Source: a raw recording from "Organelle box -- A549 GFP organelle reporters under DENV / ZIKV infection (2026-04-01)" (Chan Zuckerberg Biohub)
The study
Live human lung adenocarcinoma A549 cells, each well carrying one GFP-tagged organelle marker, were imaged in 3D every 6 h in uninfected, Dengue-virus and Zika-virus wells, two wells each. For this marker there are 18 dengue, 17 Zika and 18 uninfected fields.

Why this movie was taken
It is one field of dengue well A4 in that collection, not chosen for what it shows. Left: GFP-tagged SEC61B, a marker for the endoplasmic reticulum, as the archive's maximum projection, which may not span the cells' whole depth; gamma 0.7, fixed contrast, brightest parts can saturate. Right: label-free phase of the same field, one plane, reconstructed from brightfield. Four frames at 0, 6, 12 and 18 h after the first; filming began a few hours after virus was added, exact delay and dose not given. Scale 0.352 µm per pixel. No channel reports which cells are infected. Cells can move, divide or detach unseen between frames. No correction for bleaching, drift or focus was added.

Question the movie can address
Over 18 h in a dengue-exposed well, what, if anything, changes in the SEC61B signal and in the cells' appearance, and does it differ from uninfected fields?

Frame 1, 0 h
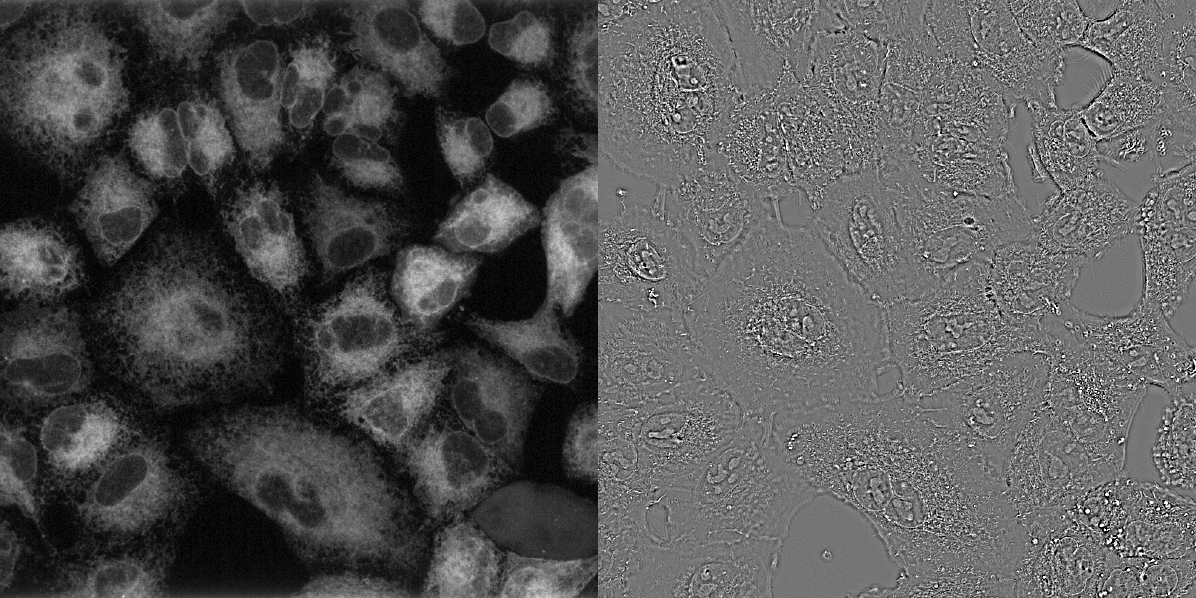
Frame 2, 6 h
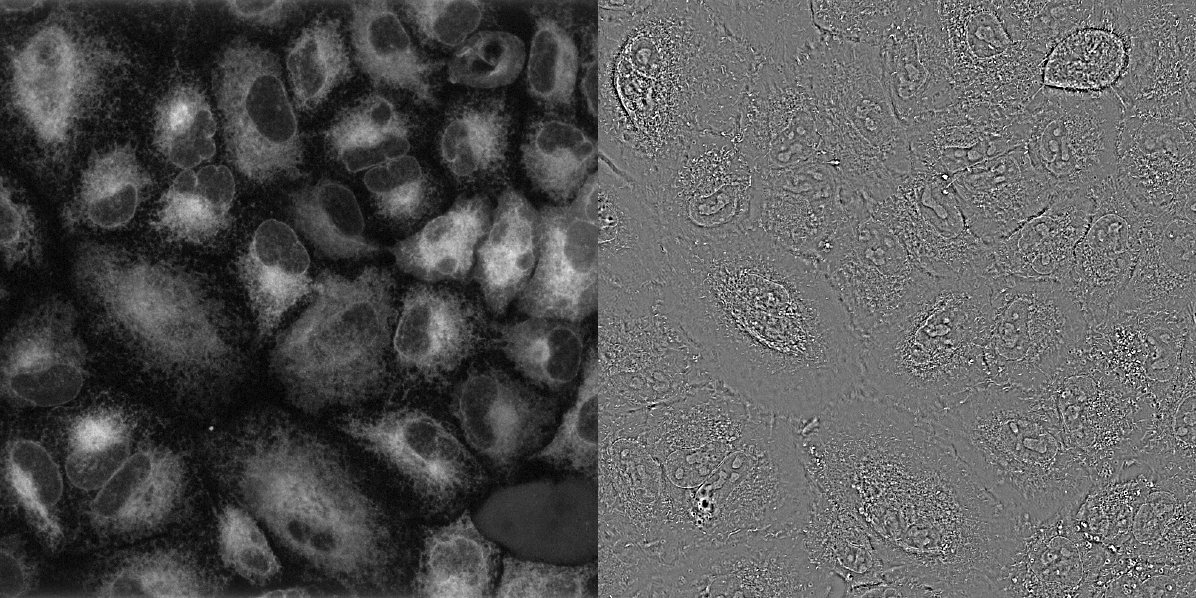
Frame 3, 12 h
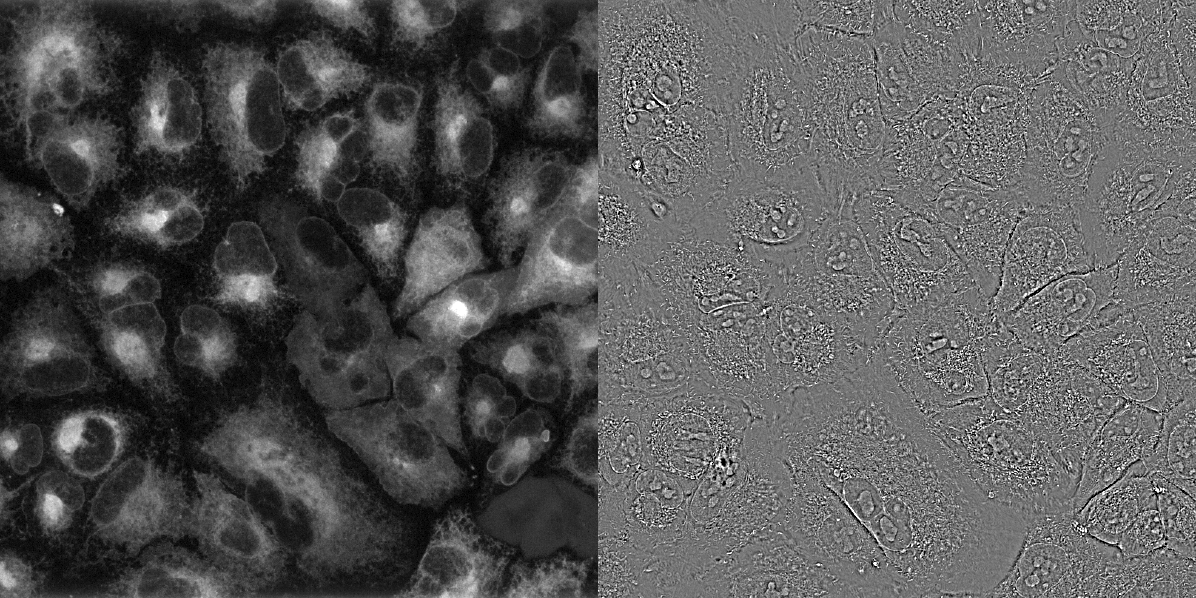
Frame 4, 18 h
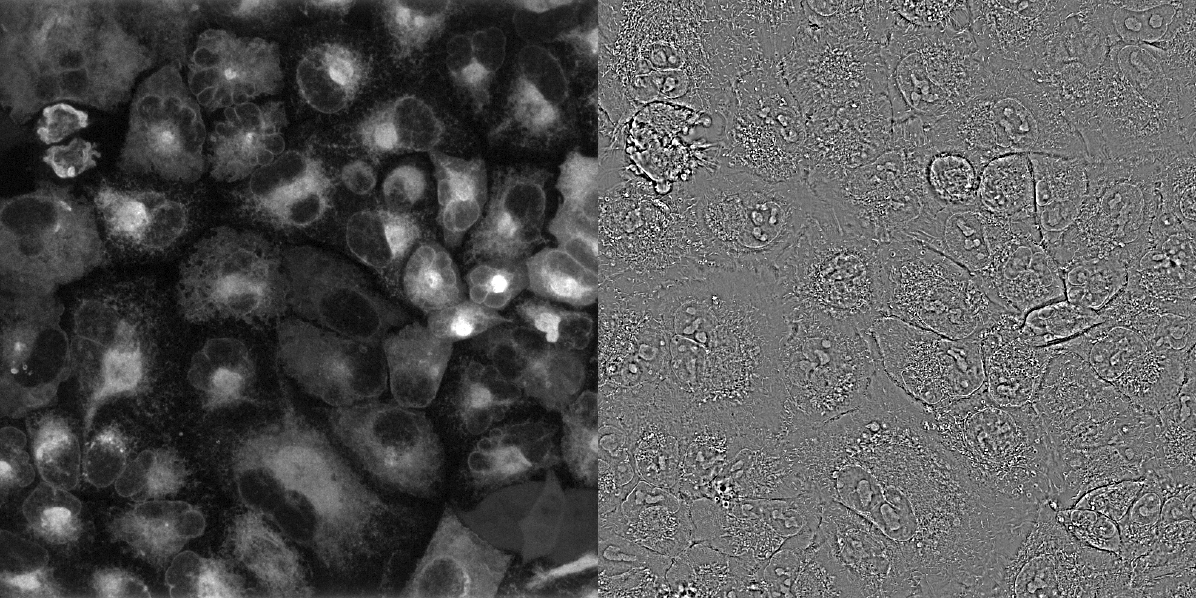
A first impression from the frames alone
SEC61B loses its network and fills cells out to their true borders while nuclei stay dark. Seen: lacy cells end in a dark fringe although phase shows the layer is nearly closed, so their thin margins hold little ER. Smooth cells fill that fringe to a sharp border, lose most of the nuclear rim, keep darker nuclei and stay attached for at least 6 h. Inference: filling margins that were ER-poor is easier to explain if some tagged SEC61B left the ER (chaperone-held in cytosol, or in the plasma membrane) than if the ER only became finer, and dark nuclei argue against fully free small GFP. Established: SEC61B is tail-anchored and needs post-translational insertion, and flaviviruses depend strongly on ER insertion machinery such as the EMC. Speculation: infection may starve or block tail-anchor insertion, so newly made SEC61B is stranded. ER sheet expansion into the margins, fine fragmentation and proteolysis remain open. A simple texture measure did not separate virus from uninfected fields, so the virus link is weak.

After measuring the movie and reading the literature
Dengue-exposed cells lose their lacy ER pattern
After 18 hours, 29 of 66 sampled spots in three dengue fields, and none that was clear in 54 spots from two uninfected fields, lay in lung cells whose lacy endoplasmic-reticulum marker had become an even haze out to the cell edge; whether the marker has left the membrane was not tested.

SEC61B normally draws a lacy ER that thins towards the cell edge, leaving dark seams between neighbours. In this dengue field, by 12 and 18 h, cells at and right of centre and later near the top show instead an even haze running to a sharp border. Lacy neighbours in the same frame stay crisp and saturation is negligible, so defocus and clipping do not explain it.

What could not be tested comes first. There is no infection stain, second ER marker, z-stack, FRAP or blot. The cause and the membrane or cytosolic nature of the haze are therefore untested.

The association with virus wells was tested. In shuffled, label-hidden tiles at 18 h, 29 of 66 dengue points lay in smooth cells, against 0 of 54 definite uninfected points; if all 8 ambiguous or unclear uninfected tiles are counted, it is 29/66 against 8/54. Zika field ZIKV2_1 gave 4 of 12. An automatic texture share agreed: at 18 h 0.133-0.202 in five virus-exposed fields and 0.055-0.078 in two uninfected ones, from 0.062-0.101 and 0.050-0.086 at 0 h. This applies to the counted fields only: three dengue, one named Zika, one of inferred identity and two uninfected. Tiles share cells, wells are two per condition, and blinding was imperfect.

Against it: a field-wide texture statistic found nothing; texture separates scored smooth from lacy points only weakly (AUC 0.69 and 0.67); and virus fields were already slightly smoother at 0 h. The first reader's 'rim mostly lost' fails, since rim ratios overlap. Nuclei are dark in smooth and lacy cells alike, so they cannot show a new compartment.

The simplest reading is ER remodelling. Many smooth cells carry a bright juxtanuclear clump (by eye), and flaviviruses are known to gather ER there (PMC10754076); ER expansion is linked to FAM134B cleavage (PMC6971992). Hand-picked smooth patches keep more texture than featureless cells (0.99 against 0.42-0.49). SEC61B stranded outside the ER stays possible; it inserts partly through EMC and TRC40 (PMC5788257), but nothing here shows failed insertion. Small free GFP is unlikely, as nuclei exclude the signal. The maximum projection could itself smooth a thickened cell, and phase ridges at 12 h fit that, though several smooth cells are broad and dim.

No paper accompanies the record. Ten searches found no report of SEC61B turning to an even, border-filling haze in flavivirus infection; that is what is left as new beside PMC10754076. A luminal ER marker with a viral stain would decide.

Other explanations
1. Tagged SEC61B partly outside the ER (chaperone-held in cytosol, or plasma membrane), about 27%. For: even fill to sharp borders, near-floor texture in the dimmest cells; Sec61b insertion partly needs EMC and TRC40 (PMC5788257). Against: texture mostly above floor, rims present; dependence on two routes makes an EMC block alone less sufficient. Dark nuclei do not decide: ER-bound, plasma-membrane and large-complex tag all predict them.

2. Projection and thickness, about 13%: in a thicker or contracted cell, the maximum projection stacks more ER and looks smooth. For: phase ridges round the cluster at 12 h. Against: several smooth cells are broad and dimmer than neighbours. Not testable without the z-stack.

3. Proteolytic release of GFP or a dying stage, about 7%. Small free GFP should enter nuclei; the flat dim cells, with almost no nuclear contrast, show how a nucleus-filling signal looks. Smooth cells do not look like dying cells in phase. A cleaved tag in a large complex is not excluded.

4. Focus, confluence, clone or well effect, about 3%. Lacy neighbours stay sharp; uninfected fields are crowded by 18 h without the change; two dengue wells and one Zika well show it. But there are only two wells per condition, and uninfected fields began sparser than this one.

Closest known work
Nearest: PMC10754076 (opened in passages): Zika and dengue gather about half of the ER into perinuclear main replication compartments, shown by live imaging. Same: juxtanuclear ER clumps over time. Differs: another ER marker; no even border-to-border haze in the passages read. Left as new: the smooth, border-filling SEC61B haze outside the clump.
PMC7708840 (opened in passages): fixed Zika-infected U87 cells with Sec61beta-GFP and a luminal marker; dense central tubular matrix. Same marker; differs: no smooth whole-cell fill in the passages read.
PMC9640912 (opened in passages): live dengue-infected cells, rising perinuclear ER signal; no peripheral haze in the passages read.
PMC6971992 (review, opened in passages): FAM134B cleavage and ER expansion.
PMC5788257 (opened in passages): Sec61b depends partly on EMC and TRC40; no virus.
PMC7354628 (opened in passages): nuclear envelope and pore changes in dengue/Zika; different readout.
PMC6609633, PMC6521869 (not opened, abstracts): flaviviruses depend on EMC.

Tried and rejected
Measurements that went against the reading or were uninformative:
- Field-wide coefficient of variation did not separate virus from uninfected fields, repeating the first reader's null.
- Texture at scored points separates smooth from lacy weakly: AUC 0.69 in round 1 and 0.67 in round 2. In round 2 the smooth median was 1.54 against 1.91, so the patch values (0.99 against 1.6) come from favourable spots.
- Virus and uninfected wells already differ a little in median texture at 0 h (virus 1.51-1.63, uninfected 1.66-1.79), so some of the gap is baseline; the 18 h rise is the better evidence. DENV1_0 and DENV2_7 rose only from 0.101 to 0.140 and 0.090 to 0.133.
- Nuclear rim ratios overlap: the rim-loss part fails.
- Dark area within covered area followed confluence and did not help.
- Label hiding was imperfect: I had seen the fields, and clumps hint at virus wells.

